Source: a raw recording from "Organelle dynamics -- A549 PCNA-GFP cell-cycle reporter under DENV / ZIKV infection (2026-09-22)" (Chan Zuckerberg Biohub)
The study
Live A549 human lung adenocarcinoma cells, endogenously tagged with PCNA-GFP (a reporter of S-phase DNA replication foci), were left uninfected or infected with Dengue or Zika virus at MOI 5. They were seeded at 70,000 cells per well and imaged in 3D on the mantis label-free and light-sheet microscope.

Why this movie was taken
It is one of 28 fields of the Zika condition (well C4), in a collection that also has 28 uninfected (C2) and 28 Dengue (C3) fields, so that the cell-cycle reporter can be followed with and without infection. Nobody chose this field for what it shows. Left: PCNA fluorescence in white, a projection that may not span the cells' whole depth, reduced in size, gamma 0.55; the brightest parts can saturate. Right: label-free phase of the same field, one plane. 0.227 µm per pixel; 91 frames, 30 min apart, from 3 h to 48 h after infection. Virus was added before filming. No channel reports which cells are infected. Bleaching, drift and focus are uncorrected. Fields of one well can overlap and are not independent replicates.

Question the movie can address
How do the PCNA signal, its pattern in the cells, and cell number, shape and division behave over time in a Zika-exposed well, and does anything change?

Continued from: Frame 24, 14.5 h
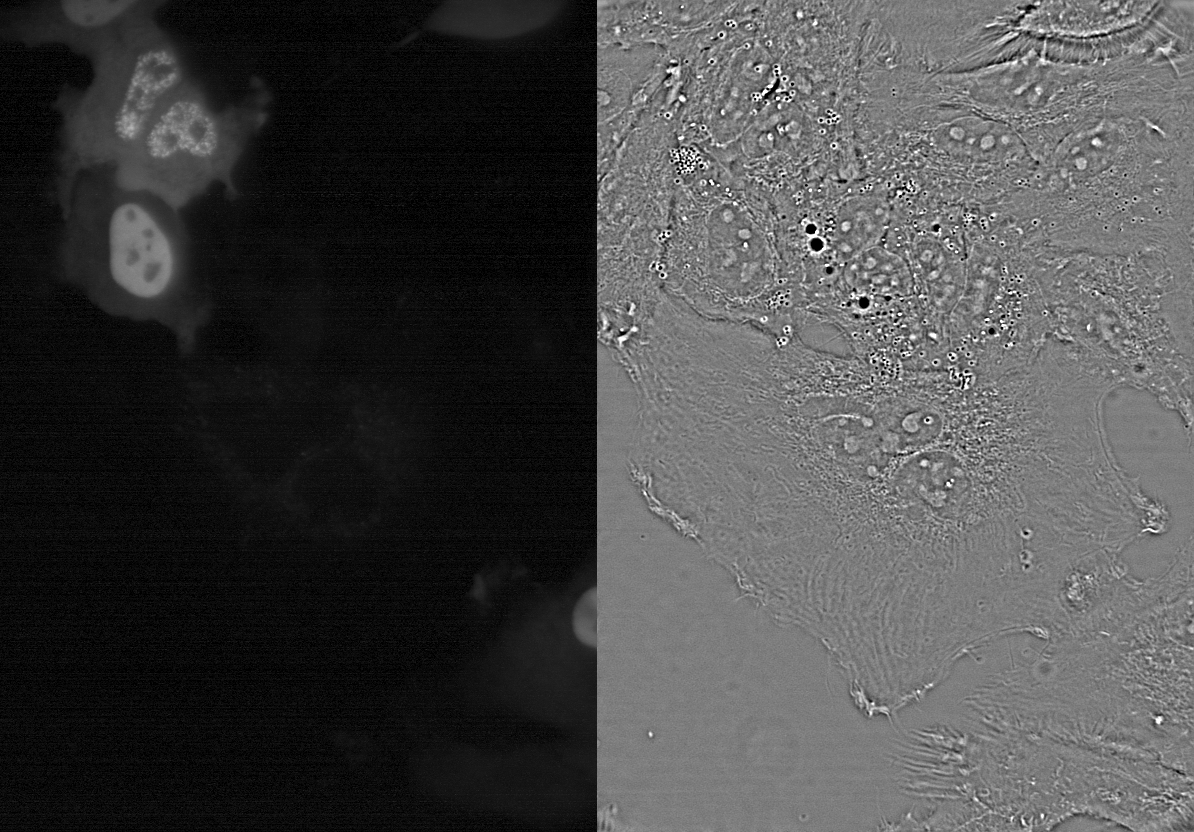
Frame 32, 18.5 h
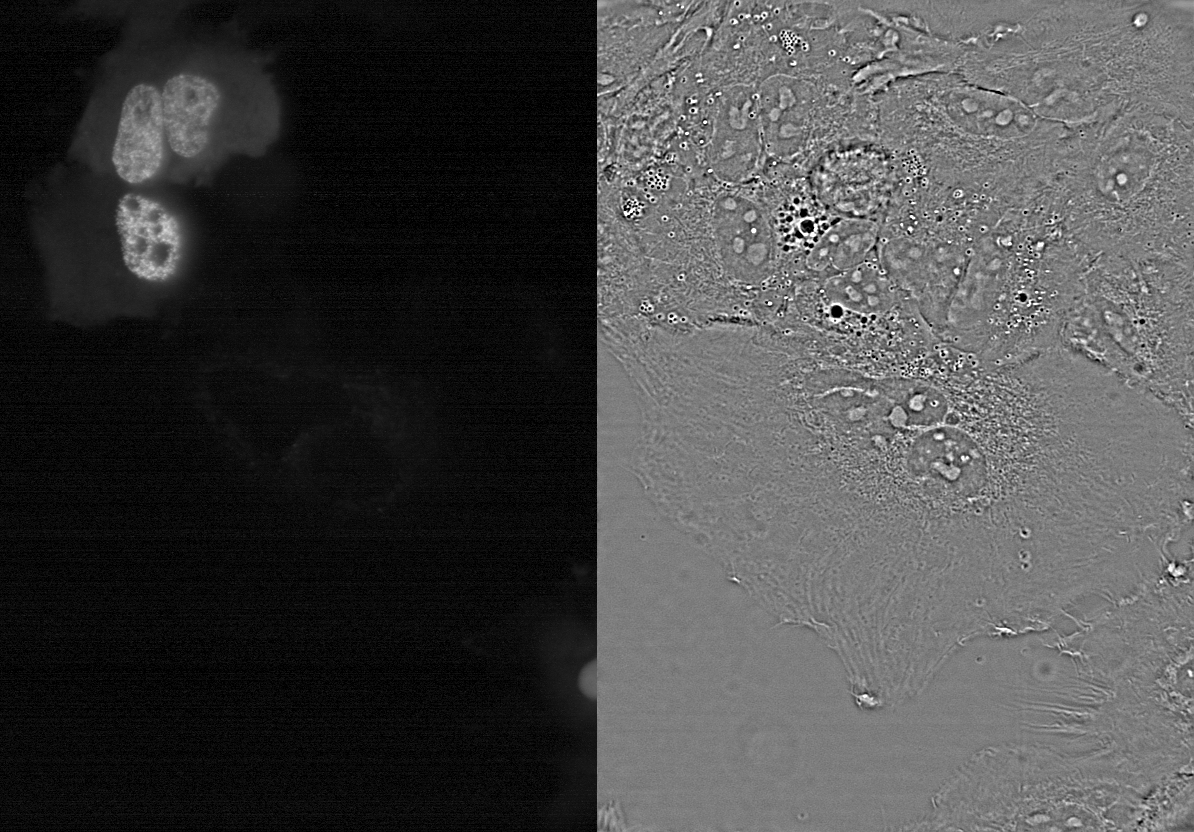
The long-smooth nucleus starts copying DNA: PCNA is even until 17.0 h, breaks into foci at 17.5 h, and bright foci crowd the whole nucleus by 18.0 h. It has been smooth without interruption since 3 h and is not the cell that replicated earlier and divided at 6 h, so it is most simply a G1 cell entering S after at least 14 h. Re-replication without mitosis cannot be excluded, because its earlier history was not filmed. Widespread repair is less likely.

The nuclei formed by the 6 h division are still replicating. They enlarge and their foci become finer and denser, while PCNA becomes more concentrated in the nuclei than in the cytoplasm, so import or retention has improved. Their cytoplasm is now of similar brightness, and in phase the two nuclear outlines partly overlap, so the daughters probably lie over each other, which would hide their border.

Two cells without evident nuclear PCNA round up, at 16.5 and 17.0 h, then roughen and begin to flatten, probably through mitosis; the second appears as two bodies at 17.5 h, one soon hard to follow. The large spread cell extends to close its lateral gap. DNA synthesis continues, without an attributable Zika effect.

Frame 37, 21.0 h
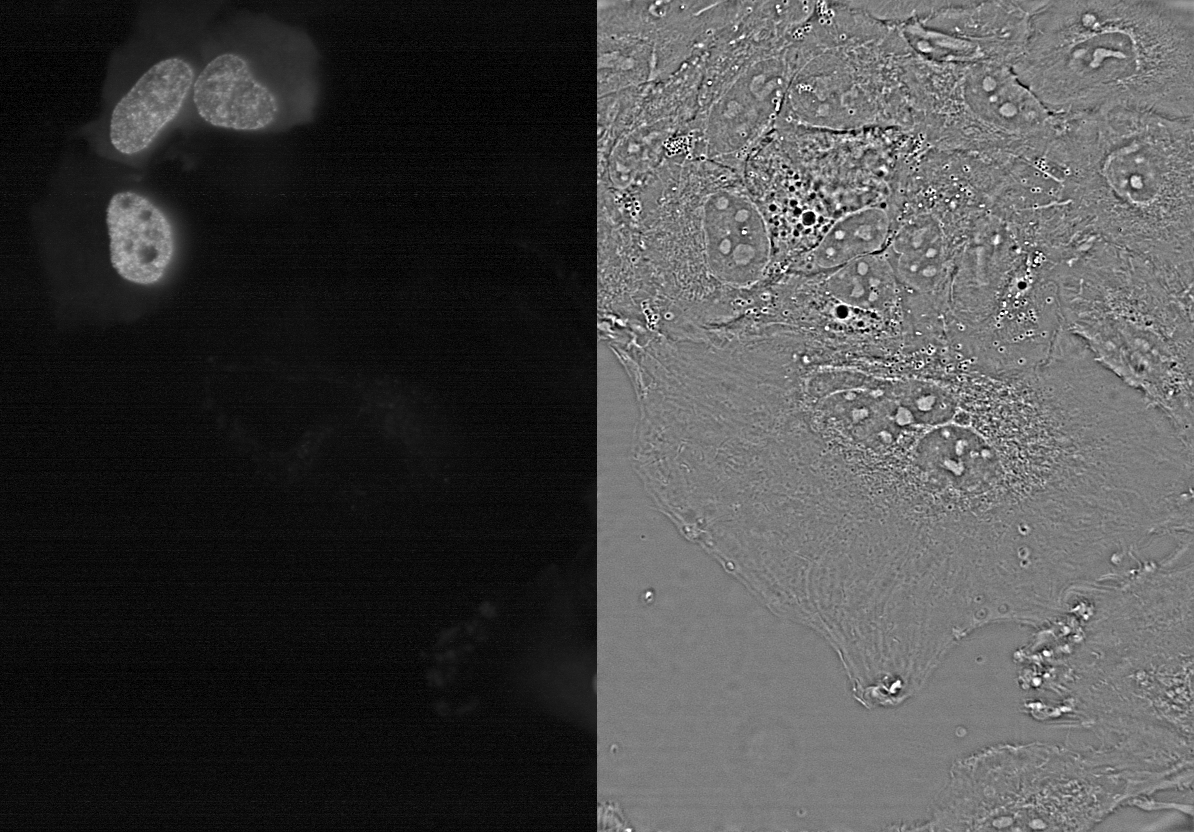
All three bright nuclei are still replicating, and their PCNA patterns show S phase advancing. In the most recent entrant, coarse foci between large dark nucleoli give way by about 20.0 h to a finer, denser texture, consistent with many more sites firing as early S proceeds. The two nuclei from the 6 h division gain clear PCNA rims with scattered internal foci by 20.5 to 21.0 h, fitting mid S with replication of peripheral chromatin. The first to start has been in S phase for about 10 h, which is not slow beside the 12.5 to 15 h of three complete S phases in an uninfected field of this experiment.

These two nuclei move apart, and the cells holding them can be told apart again: from about 19.5 h phase shows a border running between the nuclei and beyond them, and PCNA is brighter in the cytoplasm around the right nucleus than around the left. They are therefore probably separate sisters that have reached a similar stage.

The compact beaded cell above the droplet-bearing cells enlarges slowly and is an angular body by 21.0 h, which argues against death. At the lower right, a PCNA-positive cell replaces its retraction fibres with ruffles from 19.0 h; the folds carry faint cytoplasmic PCNA, probably because they are thick.

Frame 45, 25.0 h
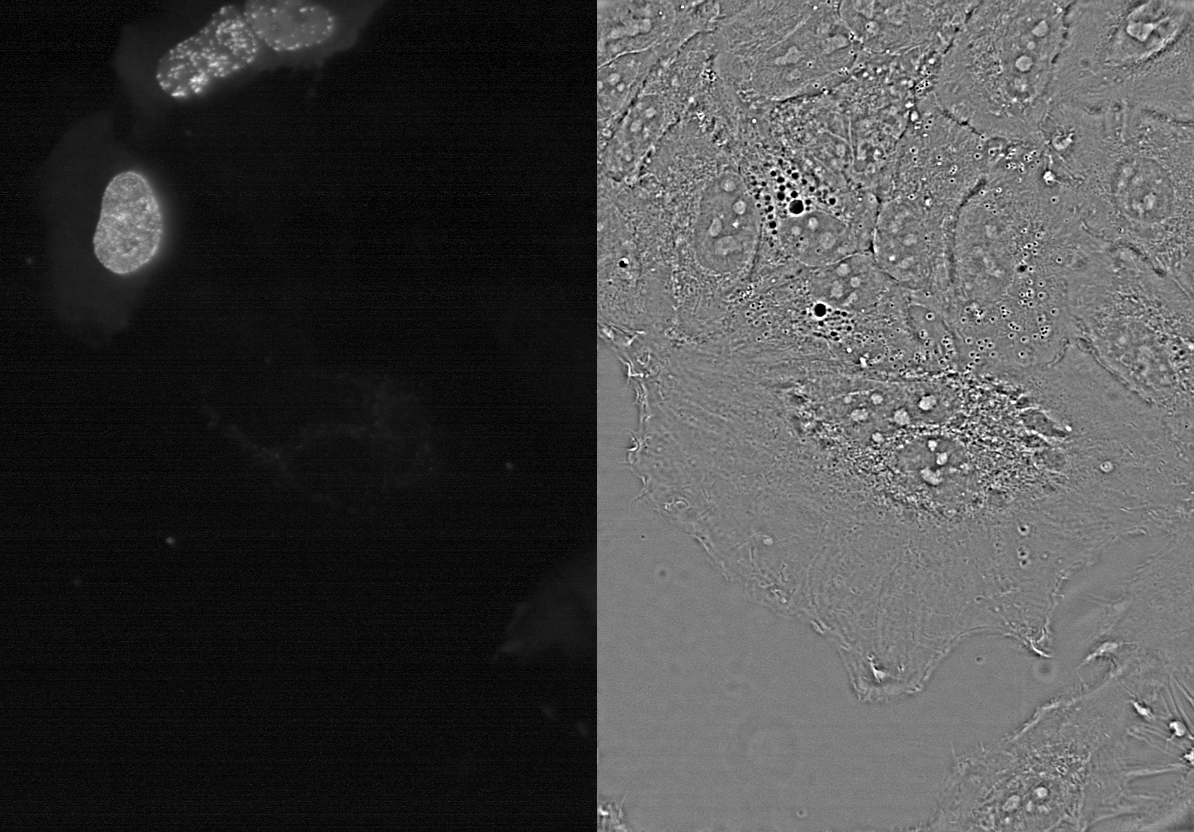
The two sisters from the 6 h division pass from mid into late S phase. Their PCNA rims and fine foci give way to isolated larger clusters at 22.5 h, then to coarse, bright foci on a dim nucleoplasm by 24.5 h. By 25.0 h the nucleus that started first has fewer, fainter foci and is closer to finishing, so their order of entry is kept. This argues against a sustained replication block, although S phase has lasted about 14 h in one and over 10 h in the other. The cells press together and shift to the field edge; at 22.5 h the cytoplasm beside the right nucleus still carries almost twice the PCNA signal of that beside the left, and a line runs between the nuclei at 23.5 h, as expected for two adjoining cells.

The newer entrant reaches mid S: its foci gather at the nuclear rim by 24.5 h, while its nucleolar voids become hard to see, perhaps through perinucleolar replication or nuclear rotation.

In the large spread cell, the granular organelle zone around its nuclei coarsens and grows ragged from 24.5 h. Organelle clustering or stress is plausible. Zika remodels ER in other work, but nothing here identifies that cause. The angular cell near the droplets flattens further, consistent with survival.

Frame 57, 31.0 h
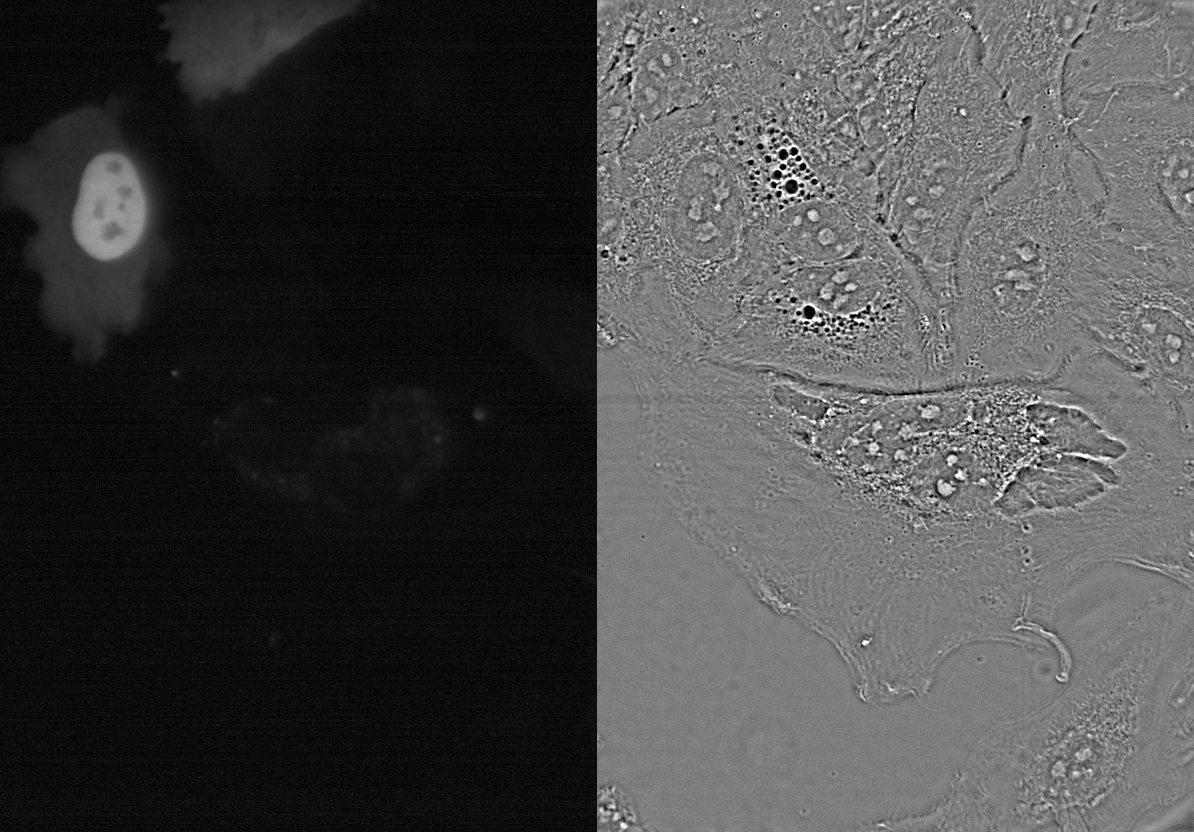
The newer replicating cell completes its S phase and enters G2. Its fine, rim-weighted PCNA persists to 27.0 h, coarsens into large late-replication foci by 29.0 h, then becomes even around clear nucleoli by 30.0 h as clamps unload. Entry at 17.5 h puts S phase at about 12.5 h. The sister pair above finishes in the order it began, the first by 25.5 h and the second by 26.0 h, giving about 14.5 and 11.5 h; their lag shrinks from 3.5 h to about half an hour. In an uninfected field of this experiment three complete S phases took 12.5 to 15 h, so none of these is clearly slowed.

A border stays visible between the sisters until 27.5 h. By 28.0 h both have pulled in at the field edge, leaving a gap with retraction fibres below, and at 28.5 h blebbing and spreading lobes return with diffuse PCNA. This suggests mitosis of both within the same half hour after about 2 h of G2, though no division is visible.

In the large spread cell, the organelle zone opens at one end into smooth, sharply bordered lobes, already present by 26 h and larger afterwards. Swollen vacuoles or organelle-free cytoplasm are possible. Zika causes extensive ER-derived vacuoles in other cells (PMC6971992), but this cell's infection is unknown, and it keeps its nuclei and spread lamella.

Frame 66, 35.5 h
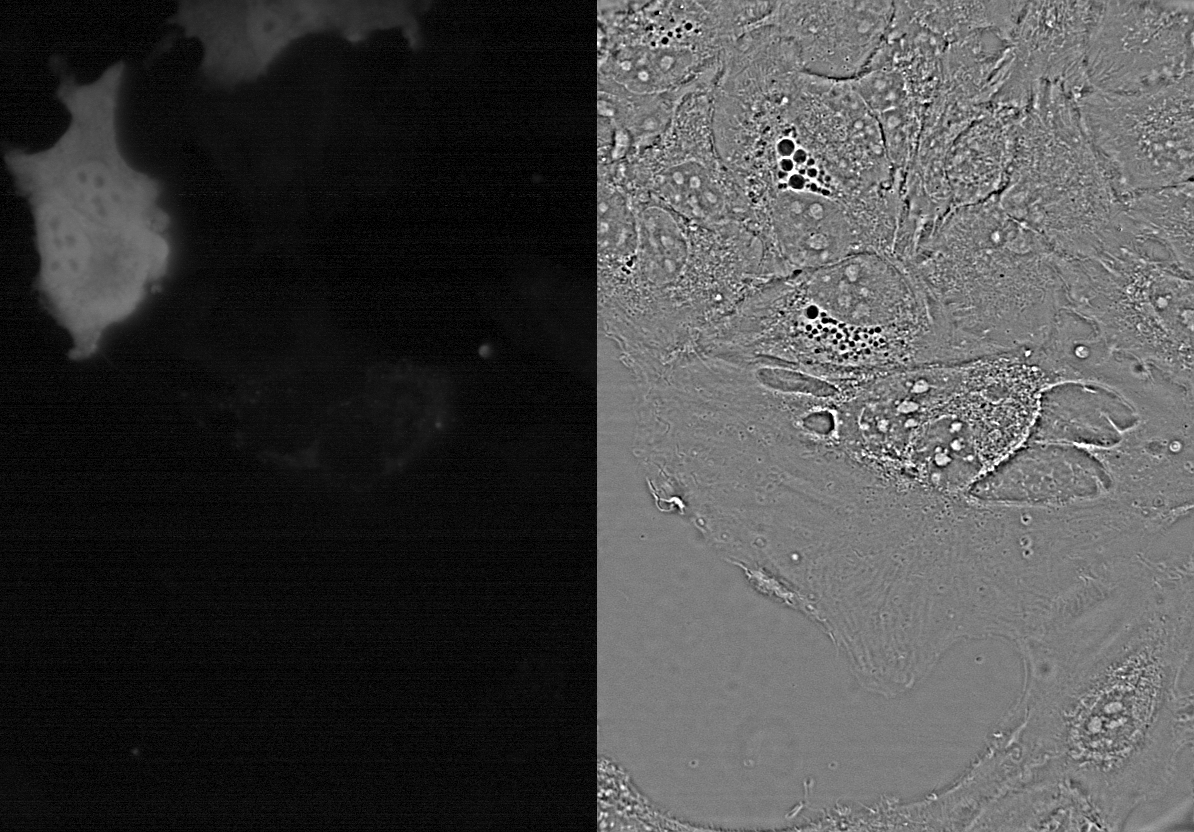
The G2 cell enters mitosis and splits. By 32.0 h it is a sphere on retraction fibres with PCNA released throughout, and a faint central band probably marks the metaphase plate. At 32.5 h two blebbing halves meet at a clear seam, and by 33.0 h each shows a nucleus with forming nucleoli. Three hours later PCNA is still about as strong in the cytoplasm as in the nuclei, as after the 6 h division, so slow re-import may be normal early G1 behaviour of this reporter rather than a defect. As the daughters slide together their seam is less sharp but can still be traced as an arc of brighter signal along the lower cell, so overlap explains it.

PCNA-dim cells nearby divide at a brisk pace. One rounds by 32.5 h and becomes two beaded bodies by 33.0 h, directly supporting the post-mitotic reading of such pairs. Another contracts at 34.0 h, is a sphere at 34.5 h and is beaded and re-spreading by 35.0 h, and a third rounds at the field edge at 33.0 h.

In the large spread cell, the smooth lobes gain continuous borders and a small rounded one forms at the opposite end, favouring enclosed vacuoles. Whether Zika causes them is unknown; division continues around it.

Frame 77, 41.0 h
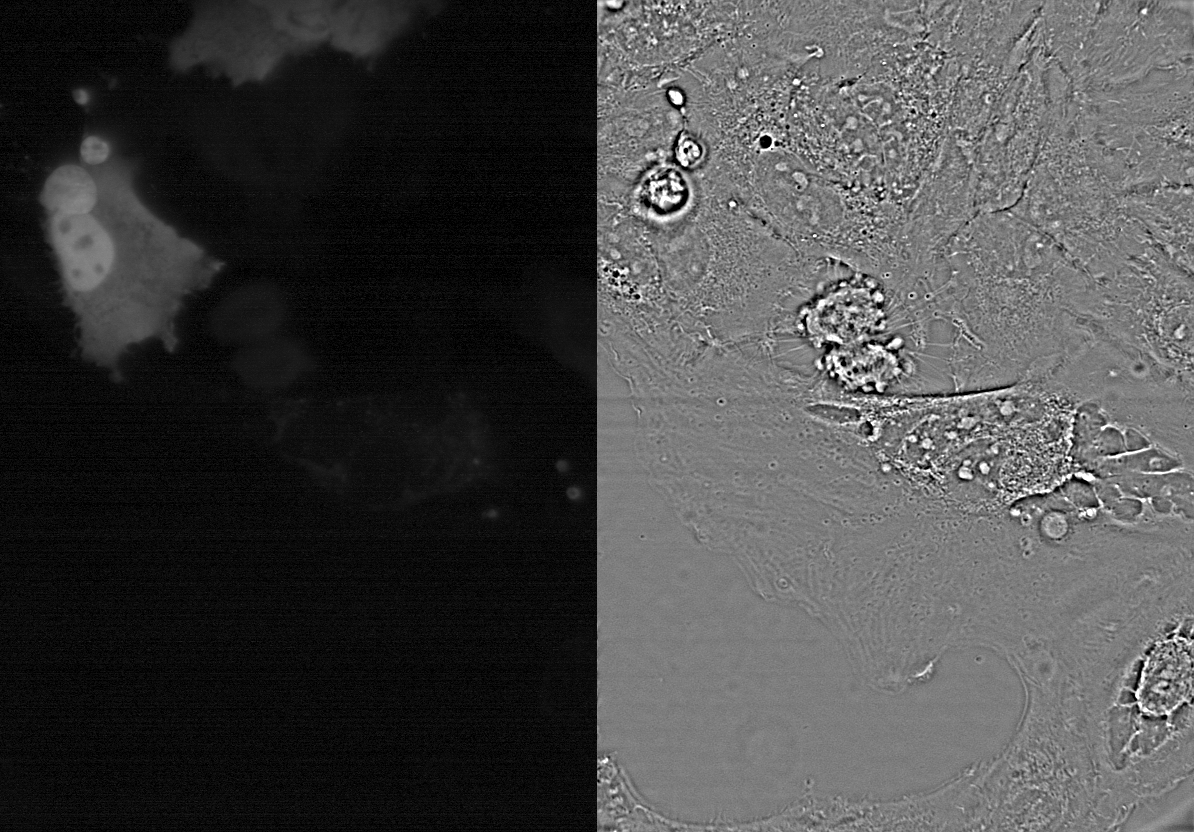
One daughter of the 32 h division dies while its sister lives. Both nuclei are intact at 38.0 h. By 38.5 h the upper daughter, about 6 h old, has contracted into a blebbing mass, and by 40.0 h it has broken into smooth, PCNA-filled spheres, most consistent with apoptosis. In the survivor, PCNA shifts from cytoplasm to nucleus, staying smooth around nucleoli, as expected for G1 import and retention before S phase.

The lower droplet-bearing cell contracts at 40.0 h, is a sphere at 40.5 h and is two beaded bodies on retraction fibres at 41.0 h, probably new daughters. Visible droplets dwindle in the upper cell too; lipid use or a focus change could explain this.

In the large cell, the smooth lobes persist and become crossed by strands, so they could be merging vacuoles or organelle-poor cytoplasm between strands. From about 39.5 h the lower-right cell goes the same way: its organelle zone coarsens and compacts, and bordered clear areas open around it. A shared stress, possibly Zika, becomes more plausible, but neither the death nor these changes can be assigned to infection.

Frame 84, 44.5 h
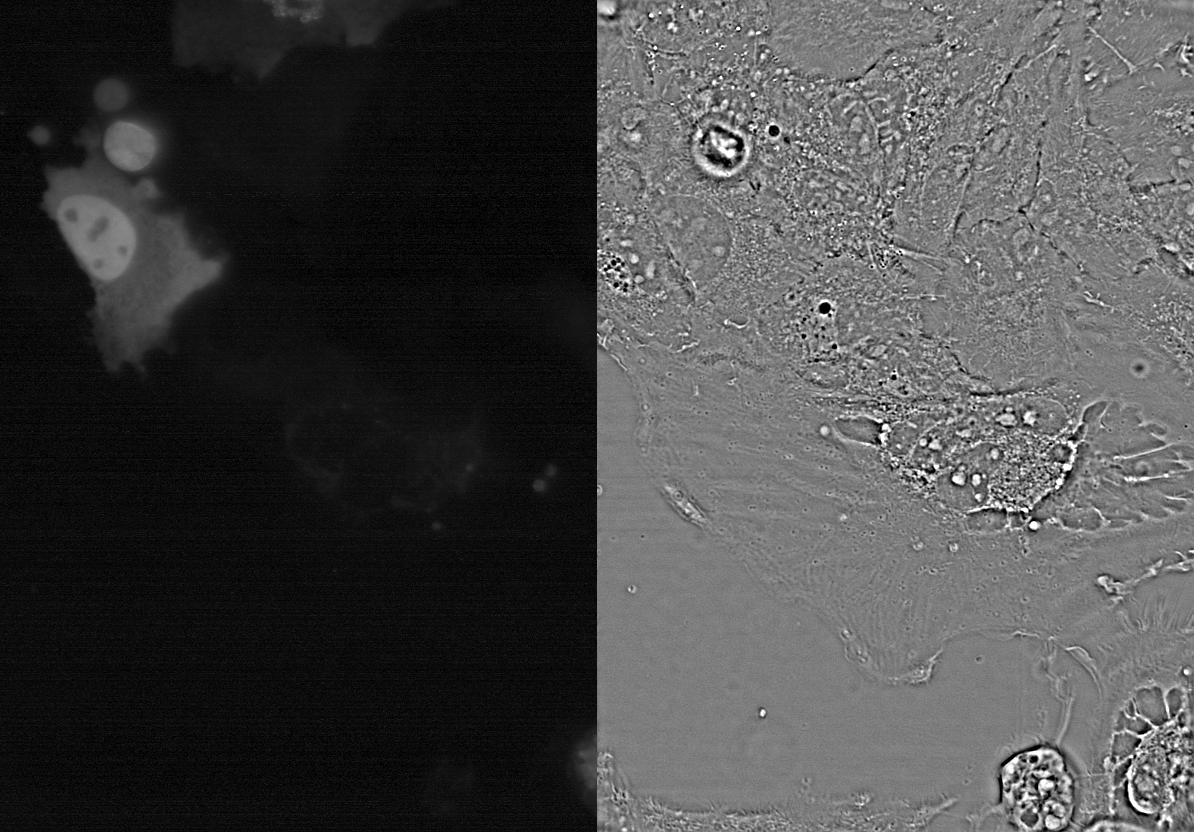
DNA replication begins in a new generation while another cell contracts and probably dies. At the upper edge, a nucleus in the cells that came from the 28 h mitosis is smooth at 41.5 h and carries PCNA foci from 42.0 h, so this descendant of the 6 h division enters S phase after roughly 14 h of G1. The surviving daughter of the 32 h division is still in G1: about 12 h after mitosis its PCNA is smooth around sharp nucleoli. The daughters of the 6 h division needed only about 5 and 8.5 h, so these G1 phases are longer, but two cells cannot show a viral delay. The remains of the dead sister keep PCNA in smooth spheres, so their membranes still hold protein, as expected for apoptotic bodies before lysis.

The beaded pair flattens into two cells by 41.5 h, confirming division. A PCNA-dim cell beside the spheres pulls in on radial fibres at 43.5 h, appears as two beaded bodies at 44.0 h and is flat by 44.5 h, so mitosis and re-spreading remain quick.

At the lower edge, a spread cell contracts abruptly at 43.0 h and does not re-spread, while its surface smooths into bulging compartments; early death is possible. A PCNA-bright rounded body has also entered at the lower right edge. The neighbour's organelle zone is now ringed by clear spaces crossed by strands, as in the large cell, without proof of infection.

